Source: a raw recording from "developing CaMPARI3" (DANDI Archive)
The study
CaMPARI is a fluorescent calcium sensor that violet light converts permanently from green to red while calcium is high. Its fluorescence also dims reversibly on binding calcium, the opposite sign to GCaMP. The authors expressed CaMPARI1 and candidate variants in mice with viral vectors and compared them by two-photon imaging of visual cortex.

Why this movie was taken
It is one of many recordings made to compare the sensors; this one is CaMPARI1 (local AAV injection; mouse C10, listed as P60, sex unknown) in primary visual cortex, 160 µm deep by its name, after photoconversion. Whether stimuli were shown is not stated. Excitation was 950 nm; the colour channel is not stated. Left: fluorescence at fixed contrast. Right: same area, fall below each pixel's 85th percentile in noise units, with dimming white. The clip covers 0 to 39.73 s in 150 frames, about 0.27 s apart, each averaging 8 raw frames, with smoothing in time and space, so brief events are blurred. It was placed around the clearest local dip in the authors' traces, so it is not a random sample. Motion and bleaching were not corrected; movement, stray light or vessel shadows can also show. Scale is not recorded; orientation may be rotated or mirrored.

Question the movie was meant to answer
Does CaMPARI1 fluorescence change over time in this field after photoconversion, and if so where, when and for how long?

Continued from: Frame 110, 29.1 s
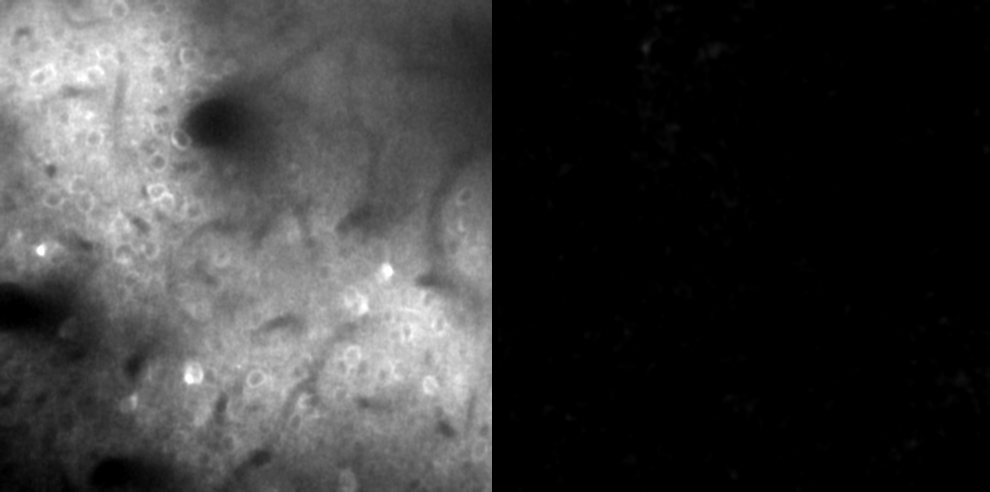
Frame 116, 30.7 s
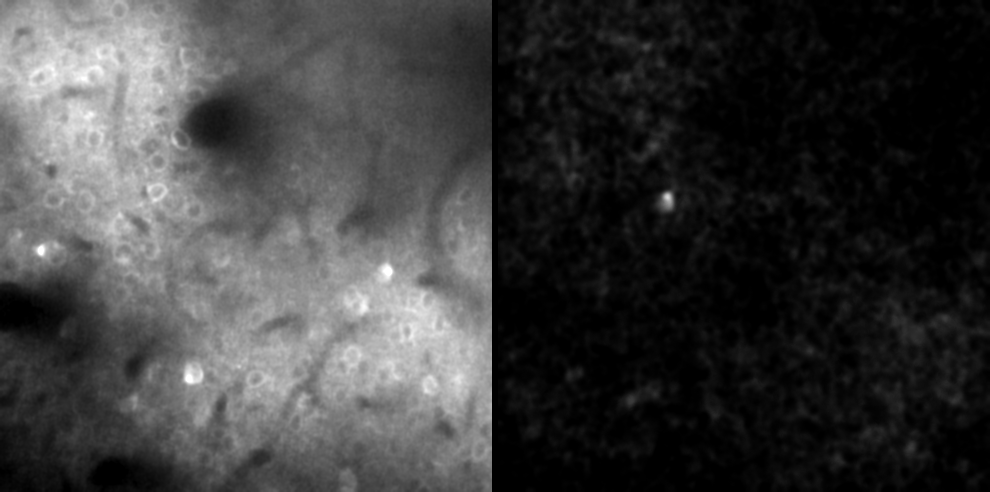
A third loosely shared rise in calcium is probably beginning, again about 12 s after the one before, and one neuron is already loading strongly. Such regular spacing suggests repeated visual stimulation; a published study with the same sensor used gratings shown for 4 s with 4 or 8 s of grey between them (PMC9871923), though none is documented here. Weak, grainy neuropil dimming gathers in the upper left and lower right from about 29.9 s and strengthens steadily to 4–5% by 30.7–30.9 s.

A compact site beside a bright ring-shaped soma in the left half starts at almost the same moment and climbs steeply, to about 18% below baseline at 30.7 s. The cell there, conspicuous at 29.1 s, has sunk almost into the surrounding haze, while the ring touching it loses no more than the neuropil does. Such sharp separation between neighbours fits one cell's own run of spikes; a change in light or focus should affect both.

Haze and soma start within a frame of each other, so fine processes and this cell probably receive their drive together. The diffuse part remains open to a depth or light change. Weak spots low in the left half may be further recruits. The small upper-edge trace does not grow.

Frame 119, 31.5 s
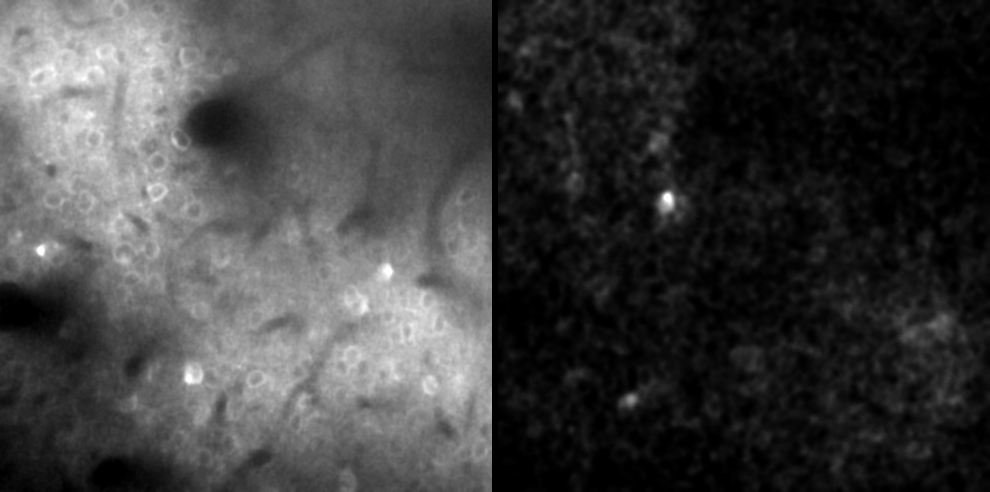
The third shared rise is still building, and it is probably drawing in more neurons. The strongly loaded cell in the left half dims further between 30.7 and 31.5 s while the bright ring touching it stays plain, so calcium is probably still outpacing clearance in that one neuron. It is nearing the display limit, so any slowing cannot be judged.

One of the weak low-left spots condenses into a compact site by 31.2 s, more like one cell firing than haze. In the lower middle, a rounded, soma-sized patch grows gradually from 30.9 s; its filled shape and lack of a clear ring suggest a neuron slightly out of focus. A faint vertical line ending in a small spot in the upper left may be a dendrite reaching its soma, or an edge displaced by movement.

Neuropil dimming also deepens, most in the lower right, where a brighter patch forms. This fits locally concentrated input, though a slight tilt or focus change could contribute.

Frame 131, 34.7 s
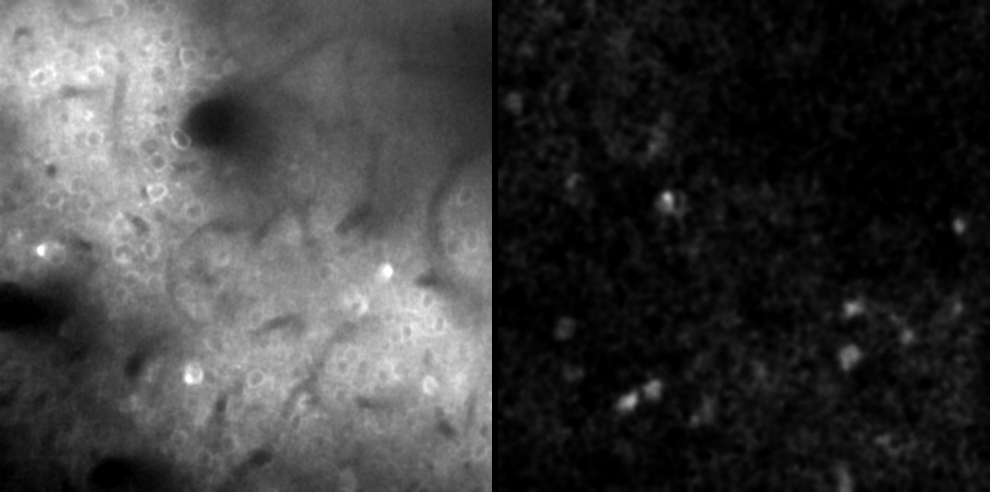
The third shared event is easing unevenly in the neuropil while individual neurons keep joining. The lower-right patch is strongest around 32.0 s, about 10% below baseline, and blends into its surroundings by about 34.5 s. The wider lower-right neuropil stays nearly 5% dim, however, while the upper left recovers further, so input has probably narrowed to one region rather than ended. Compact sites emerge there from about 33 s, one on a bright soma. A ring-shaped soma just below that one dims modestly at 32–33 s, partly recovers, and then drops abruptly between 34.1 and 34.7 s, its ring sinking into the haze, probably at the start of a fresh burst. A focus or light change would not easily give such late, separate onsets.

Elsewhere, a left-edge cell dims from 32.0 s, peaks by about 33.1 s and nearly recovers. The right-edge cell active in both earlier events returns and persists from 32.5 s at about 13%. The strongly loaded left-half neuron holds near 22–24% and begins to clear calcium only after 34.1 s, as a second cell beside the low-left site strengthens.

The upper-left line fades while the spot at its end briefly becomes ring-shaped, supporting a soma there. The rounded lower-middle patch fades with the haze, weakening its reading as a neuron.

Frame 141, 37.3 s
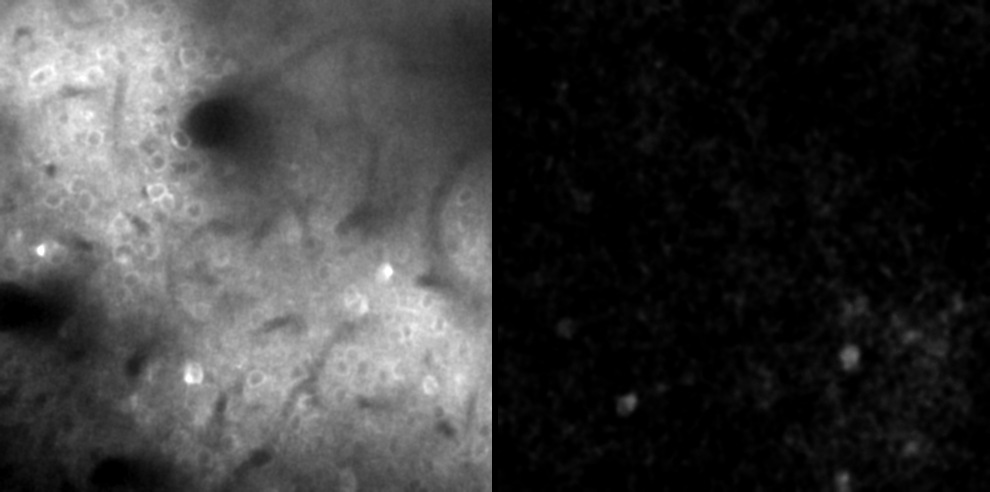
The late-joining lower-right neuron fires what is probably among the strongest bursts of this third event, then clears its calcium as the population quiets. Its fluorescence falls from 11% to 22% below baseline between 34.7 and 35.2 s, reaches about 24% at 35.5 s, then recovers steadily, still 11% below at 37.3 s. Fast entry followed by slower pumping and sensor release would give this asymmetry. A thin tail below the soma at 35.5 s may be the base of a dendrite, while neighbouring tissue loses only about 3%, arguing against a light or focus change.

Other cells keep their own timing. A ring-shaped soma just below the upper-left one rises at 35.2 s, and a right-edge site peaks at about 35.5–36.0 s; both then fade. The left-half neuron recovers most of the way by about 36.5 s, and one of the low-left pair falls to near the level of its surroundings by 36.8 s, while its partner retains about 11%. Neuropil dimming falls to about 2% in the upper left but holds at 4–5% in the lower right, where input may continue, though a slight tilt could look similar.

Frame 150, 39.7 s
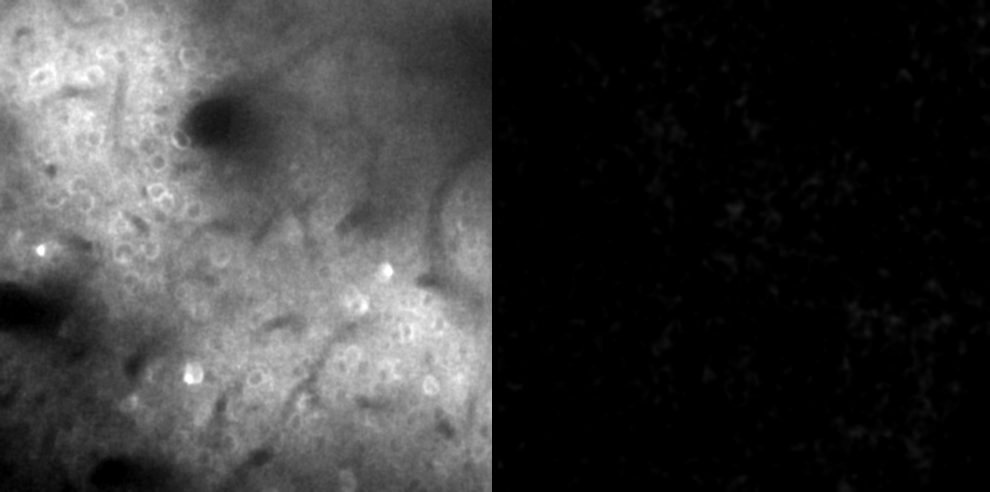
The third shared event is ending, as the last active neurons clear their calcium and the population returns to its bright baseline. The late-joining lower-right neuron keeps fading smoothly, to about 6% below baseline at 38.4 s and 2% at 39.5 s, which suggests no new burst refilled it. The remaining low-left cell holds its dimming longer, near 10% until about 38.1–38.4 s, then recovers to about 2% by 39.5 s. It probably spiked a little later or clears calcium more slowly. A site near the lower edge fades as well.

Lower-right neuropil dimming fades alongside these somata, leaving a weak patch of about 2% at 39.5–39.7 s. Local input may persist there, but a slight tilt is equally possible. Faint central grain is too weak to call activity.

After photoconversion, then, CaMPARI1 still dims reversibly in this field. Single cells dim for roughly one to several seconds, within three shared episodes that begin about 12 s apart. Similar falls, mostly at matching points of a 12-s cycle, appear in other CaMPARI1 recordings from this study, so a repeated visual stimulus is a likely driver, although none is documented here. The cells' separate timing and almost full recovery argue for calcium over bleaching or drift.

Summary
CaMPARI1 in these visual cortex neurons dims as spiking admits calcium and brightens as calcium is cleared and released from the sensor. The population starts near its bright baseline, and a single soma dims at 4.3–5.1 s. Three shared episodes follow, rising about 12 s apart (half-rise near 5.9, 18.1 and 30.3 s), with neuropil losing about 6% at peaks near 8.0–8.5, 19.2 and 32 s. Scattered somata lose up to about 24%. Where onsets were compared, they rise within a frame or so of the haze, and they often outlast it, probably through continued spiking and slow calcium release. Strong examples are the upper-edge neuron, deepest at 10.4 s, the left-half ring at 17.9–24 s, the cell touching a steady bright ring at 30–36.5 s, and the lower-right neuron from 34.1 s to about 39 s. Weak, even dips near 13.6 and 26.5 s recruit few somata. By 39.7 s nearly all cells regain their bright level.

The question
Yes: fluorescence changes reversibly in this field after photoconversion. The movie answers clearly for single somata and only partly for neuropil. Cell-confined dimming at 10.9, 18.7 and 30.7 s, against the plain fields at 0.0 and 39.7 s, shows where and when. Somata dim for roughly one to several seconds. Neuropil dims for about 5–8 s across the labelled tissue, and longest in the lower right in the third episode. Ring-shaped loss, steady neighbours and recovery favour calcium over bleaching, and the field shifts sideways by about a tenth of a pixel, too little to matter. The diffuse part is nearly even in bright and shaded tissue, so changes in excitation, focus or light absorbed by blood could add to it. Smoothing blurs onsets and durations. The clip was chosen for a dip, has no electrical recording or unconverted comparison, and cannot show how photoconversion altered the response.

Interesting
1. The 12-s spacing probably reflects repeated visual stimulation. Counted from the start of recording, falls come at 8.6–9.4 s of each 12-s cycle in this field, in another field of this mouse and in a recording from another subject; a fourth is looser. In a recording marked as visually stimulated, the first large fall comes at 8 s. Published work with this sensor used 4 s gratings separated by 4 or 8 s of grey (PMC9871923). Confidence is moderate, because no stimulus record is stored. Stimulus timestamps, or the same field in darkness, would test it.

2. Some cells rejoin and others do not. The low-left cell and the lower right-edge cell are active in all three episodes. The left-half ring dims about 15% in the first, 24% in the second and no more than its surroundings in the third, while the cell touching the bright ring is strong only in the third. If gratings of different directions were shown, this would fit tuned and broadly responsive neurons. Confidence is high for identity, low for cause. Repeated, labelled directions would test it.

3. Neuropil and somata start together, within about 0.2 s. In mouse visual cortex, neuropil responses to gratings are more reliable than those of nearby somata (PMC5519560), so shared drive is plausible, and a slower blood-volume change alone is unlikely to give such matched onsets. Confidence is moderate, because smoothing limits timing and out-of-focus light mixes the signals. Faster imaging with a calcium-insensitive fluorophore would test it.

